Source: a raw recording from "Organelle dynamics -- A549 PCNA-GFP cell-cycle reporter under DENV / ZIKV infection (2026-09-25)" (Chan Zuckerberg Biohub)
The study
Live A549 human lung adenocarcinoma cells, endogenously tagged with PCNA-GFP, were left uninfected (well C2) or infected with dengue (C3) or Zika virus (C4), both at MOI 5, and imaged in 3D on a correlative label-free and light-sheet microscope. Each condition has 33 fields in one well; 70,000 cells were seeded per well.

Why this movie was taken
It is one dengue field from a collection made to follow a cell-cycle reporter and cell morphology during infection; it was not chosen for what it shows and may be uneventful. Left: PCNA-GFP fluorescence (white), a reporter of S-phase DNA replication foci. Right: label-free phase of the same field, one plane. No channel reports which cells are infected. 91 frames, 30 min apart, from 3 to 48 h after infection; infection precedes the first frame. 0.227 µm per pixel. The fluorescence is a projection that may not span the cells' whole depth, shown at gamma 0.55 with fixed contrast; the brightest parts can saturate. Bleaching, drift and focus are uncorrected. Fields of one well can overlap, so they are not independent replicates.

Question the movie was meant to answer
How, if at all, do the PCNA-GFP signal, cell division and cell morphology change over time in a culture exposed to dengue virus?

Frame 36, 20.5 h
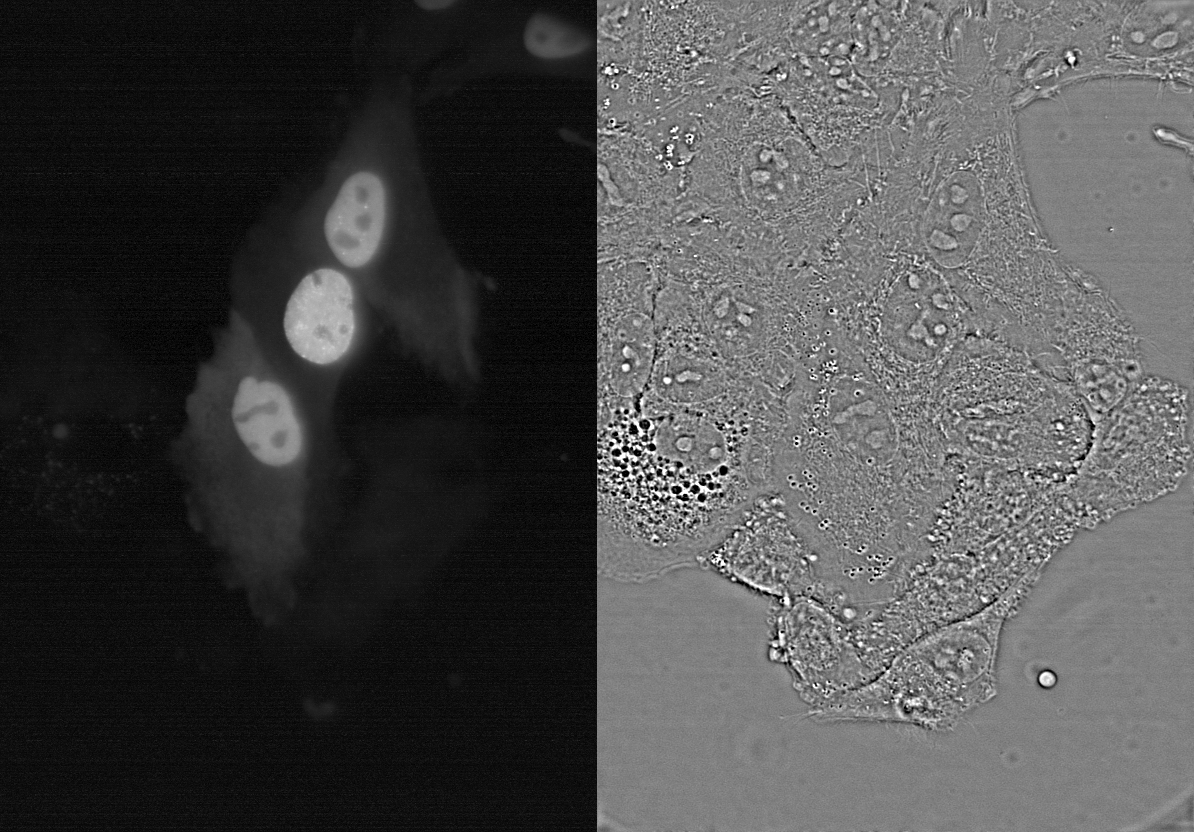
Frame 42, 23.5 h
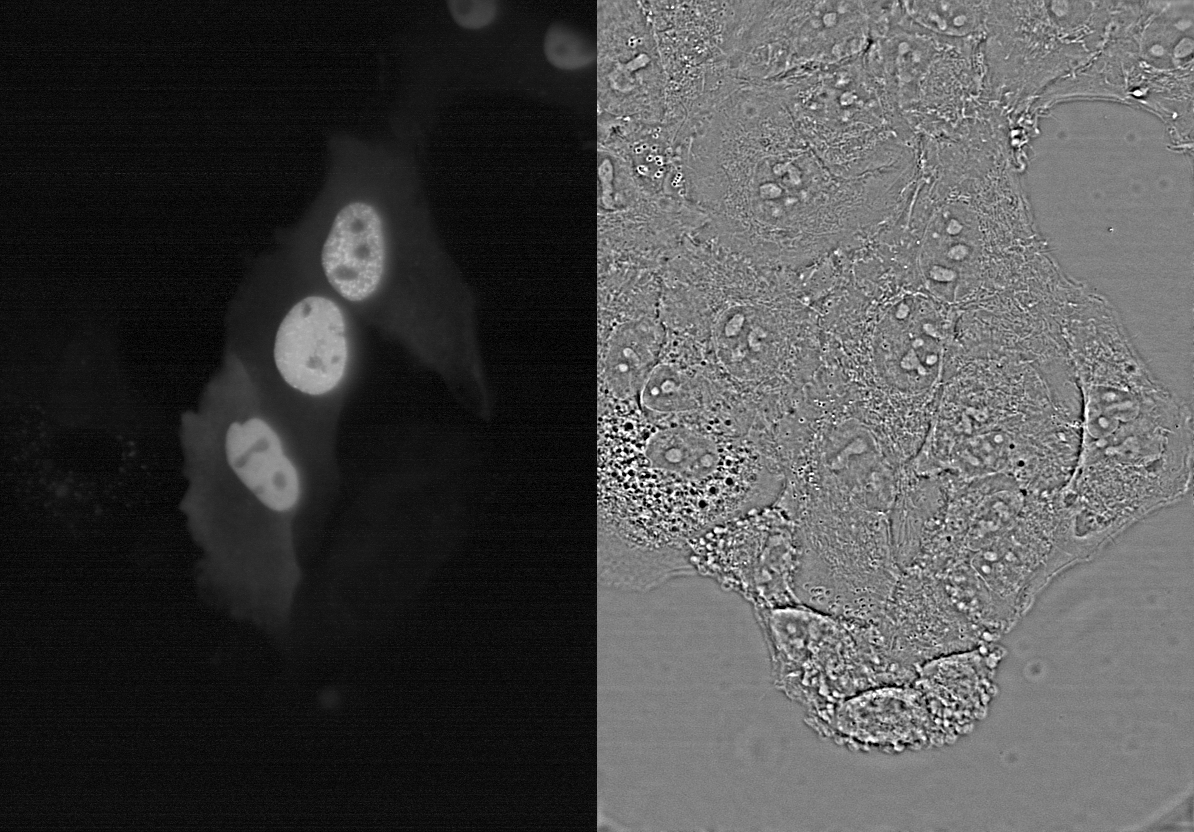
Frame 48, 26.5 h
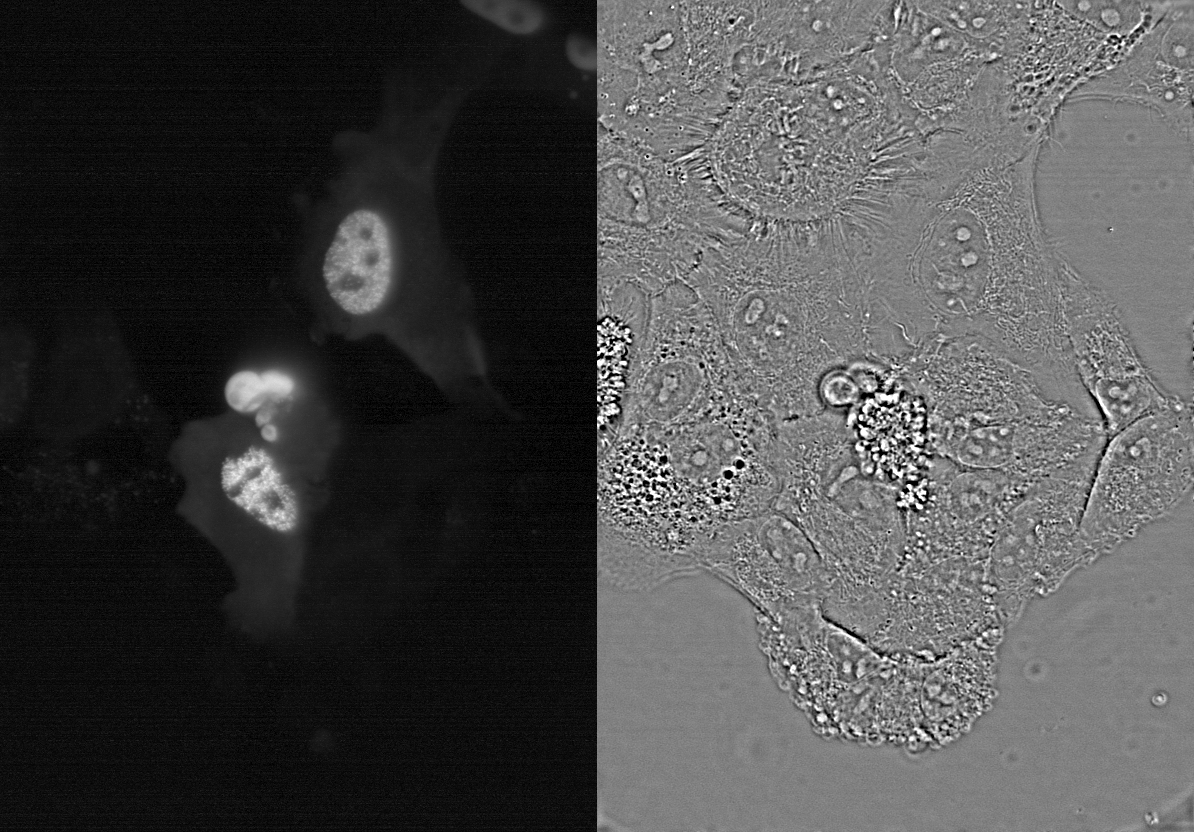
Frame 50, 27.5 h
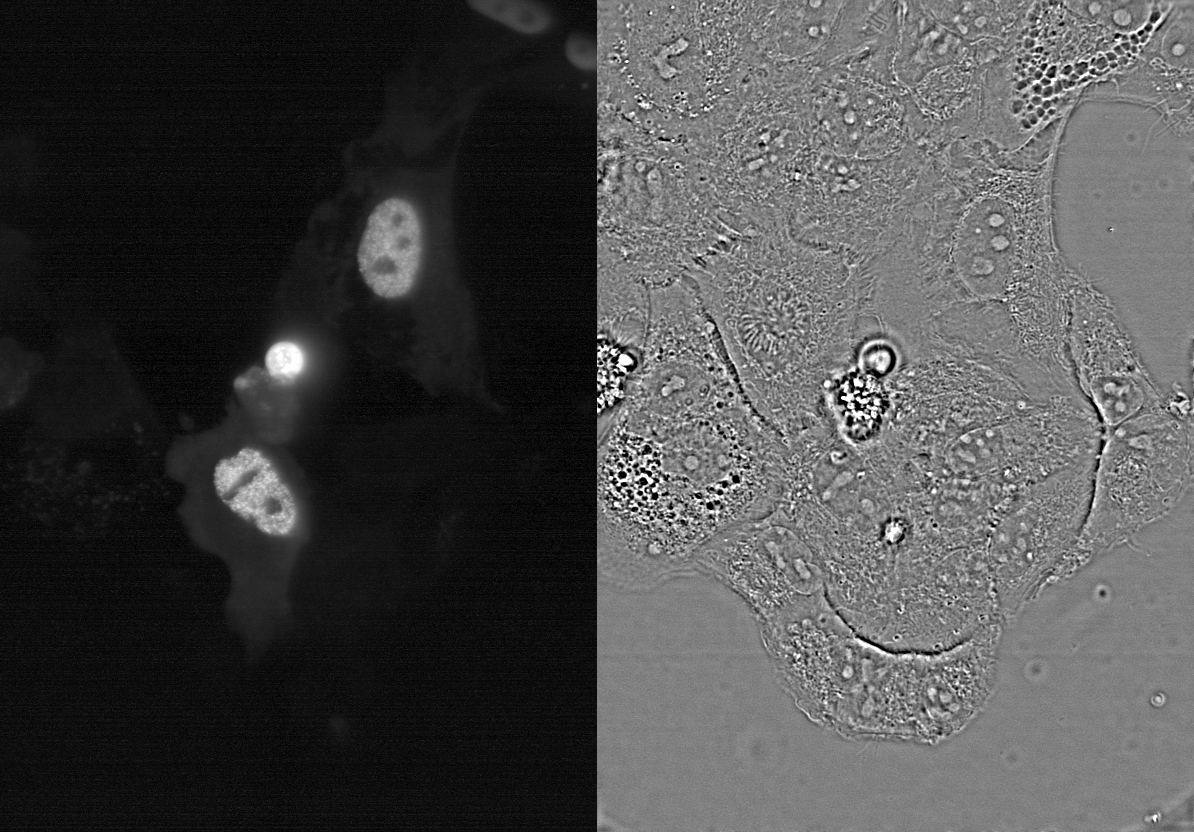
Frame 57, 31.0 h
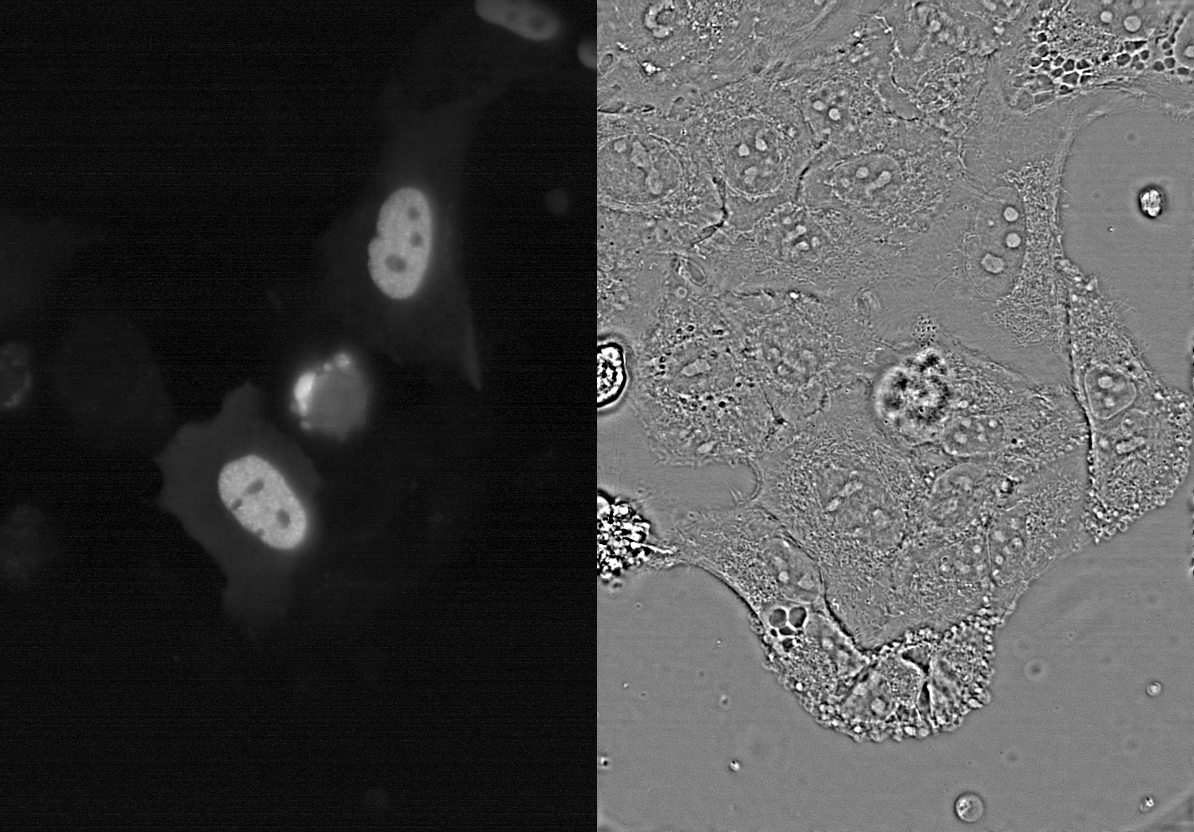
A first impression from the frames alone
Every cell followed from S entry finishes or loses its replication foci, never divides, and collapses hours later from an intact nucleus. Frames show S entry at about 10.5, 21 and 24.5 h, loss of most foci at about 19, 30 and 30 h, and collapse at 26.5, 35.5 and 46 h with no cleavage. The mother, caught at 3 h, went from focus loss to mitosis in 1-1.5 h, and the uninfected cells in the notes took about 2-4 h. The deaths occur in one apparent cycle window rather than in G1 or at the height of replication. Dengue might sensitise cells to death when they reach G2 or attempt mitosis (inference). With n=3 in one field, unmarked infection and possible phototoxicity or tag effects, cause is open.

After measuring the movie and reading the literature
Three dengue-exposed cells lose replication foci early
In a dengue-exposed culture, three of three cells that began copying their DNA lost their replication spots after about 5-8.5 hours, without the coarse late pattern seen in 18 of 18 uninfected cells, and later died without dividing, while other cells in dengue-exposed fields died at other stages.

The tests that would settle cause were not possible: no viral stain, DNA content, EdU or second well. The one test of the first reader's central idea, that deaths fall in one cycle window, came out against it.

The timeline itself is right. Three of three cells gained replication foci at 10.5, 21 and 24.5 h, lost them, never cleaved and collapsed at 26.5, 35.5 and 46 h from nuclei that looked intact one frame earlier.

Whether they finished S phase is doubtful. Normally PCNA foci coarsen to a maximum at the end of S, as published for an endogenous reporter. In the uninfected fields 18 of 18 interpretable exits reached 23-39% texture. In the dengue fields 6 of 8 measured exits fell below every control; counting two normal early exits judged by eye, 6 of 10. The main upper and lower cells faded gradually, while the daughter lost weak foci abruptly. Foci lasted 8.5, 6.5 and 5 h against 11-15.5 h in 8 of 9 controls; the ninth, a dim nucleus, measured 4 h. A late-to-mid texture ratio overlapped between conditions and gives no support. Texture also falls with brightness, but controls of overlapping brightness still peaked at 30% or more.

Projection is a partial concern. It may miss depth or blur foci in thick nuclei, but both wells share it, and nucleoli and rims stayed defined while foci faded. Raw stacks are needed.

Death is not confined to a post-S window. Of ten deaths I could stage in dengue fields, four followed focus loss, one cell had weak foci almost until collapse, and five showed no foci beforehand, four of these followed from birth. This is not a census. No PCNA-positive death was seen on sampled sheets of three uninfected fields. Failure to divide is also weaker evidence than claimed: controls took about 1.5-6.5 h from focus loss to mitosis, so the upper cell's 6 h is ordinary, the daughter's 7.5 h marginal and only the lower cell's 15.5 h clearly long. Some dengue-exposed cells finished S normally, and one then stayed undivided for at least 21 h.

The most economical account, about even odds, is that infection impairs replication and cycling in many cells and kills at several stages. That is inference. The nearest opened paper, PMC3966871, reports loss of cyclin B1, PLK1, Aurora kinases and CDK2 in dengue-infected A549 and infers a G2/M or mitotic block, so non-division is expected. What remains new is the weak or early-lost replication foci in some single cells, in three overlapping-possible fields of one well.

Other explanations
1. Completed S, then death on reaching G2 or attempting mitosis (first reader; about 15%). For: 4 of 10 staged deaths follow focus loss; nuclei enlarged. Against: 6 of 10 do not; no mitotic rounding seen before the three main deaths; foci short and without terminal peak in 3 of 3.
2. Ordinary G2 with coincidental death (about 10%). For: upper about 6 h lies within control 1.5-6.5 h, daughter 7.5 h is marginal. Against: lower 15.5 h; other4 9/50 at least 21 h.
3. Imaging, tag toxicity or bleaching (about 5%). Against: same imaging in C2, where cells divide repeatedly and none of the PCNA-positive cells was seen dying on the sampled sheets. Dengue light sensitivity remains possible.
4. Focus or projection (about 10%). Thicker cells or a projection missing part of the depth could blur or omit foci. Against: nucleoli visible and rim gradient does not fall with texture in the three main cells. Not tested in 3D.
5. Well, density or passage effect unrelated to virus (about 10%). Cannot be excluded with one well. Two early dengue-field exits look normal, which argues against a constant well effect.

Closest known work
Nearest: PMC3966871 (opened, passages). Proteomics of DENV-2-infected A549: cyclin B1, PLK1, Aurora A, CDK2, CDK4 and TOP2A at about 0.36-0.5 of mock; SILAC samples harvested at 24 h; authors infer a block in G2/M or M progression/exit. Same: A549, dengue, failure to divide. Differs: bulk, no live S-phase foci, no timing of single-cell death. Left as new: weak or early-lost PCNA foci in single dengue-exposed cells.
PMC5464964 (opened, passages): endogenous PCNA in RPE-1; foci grow and texture width peaks at the end of S. Supports the measurement; no virus.
PMC3899331 (opened, passages): live HIV Vpr imaging; G2 arrest, with death seldom in S or G2. Different virus and outcome.
PMC9640912 (opened, passages): live dengue reporter in U2OS; no cell-cycle readout in the passages opened.
Not opened, abstracts only: PMC5966567 (JEV, G1 arrest and CHK2), PMC9606669 (Zika and DNA breaks), PMC9235186 (duck hepatitis A virus, S arrest).

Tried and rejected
- Single post-S death window: rejected; 6 of 10 staged deaths in dengue fields lie outside it.
- '2-4 h' control G2: corrected to about 1.5-6.5 h.
- Late-to-mid ratio: overlaps between conditions; not used as support.
- Brightness as explanation: correlated (r = -0.61) but brightness-overlapping controls still peak at 30% or more.
- Defocus: not supported by rim gradient in three cells; segmentation was unreliable on some coarse-focus frames.
- Hand-picked controls: replaced by automatic detection, with the exclusions listed.
- Not done: phase mitosis counts, a full death census, Zika, raw 3D stacks.

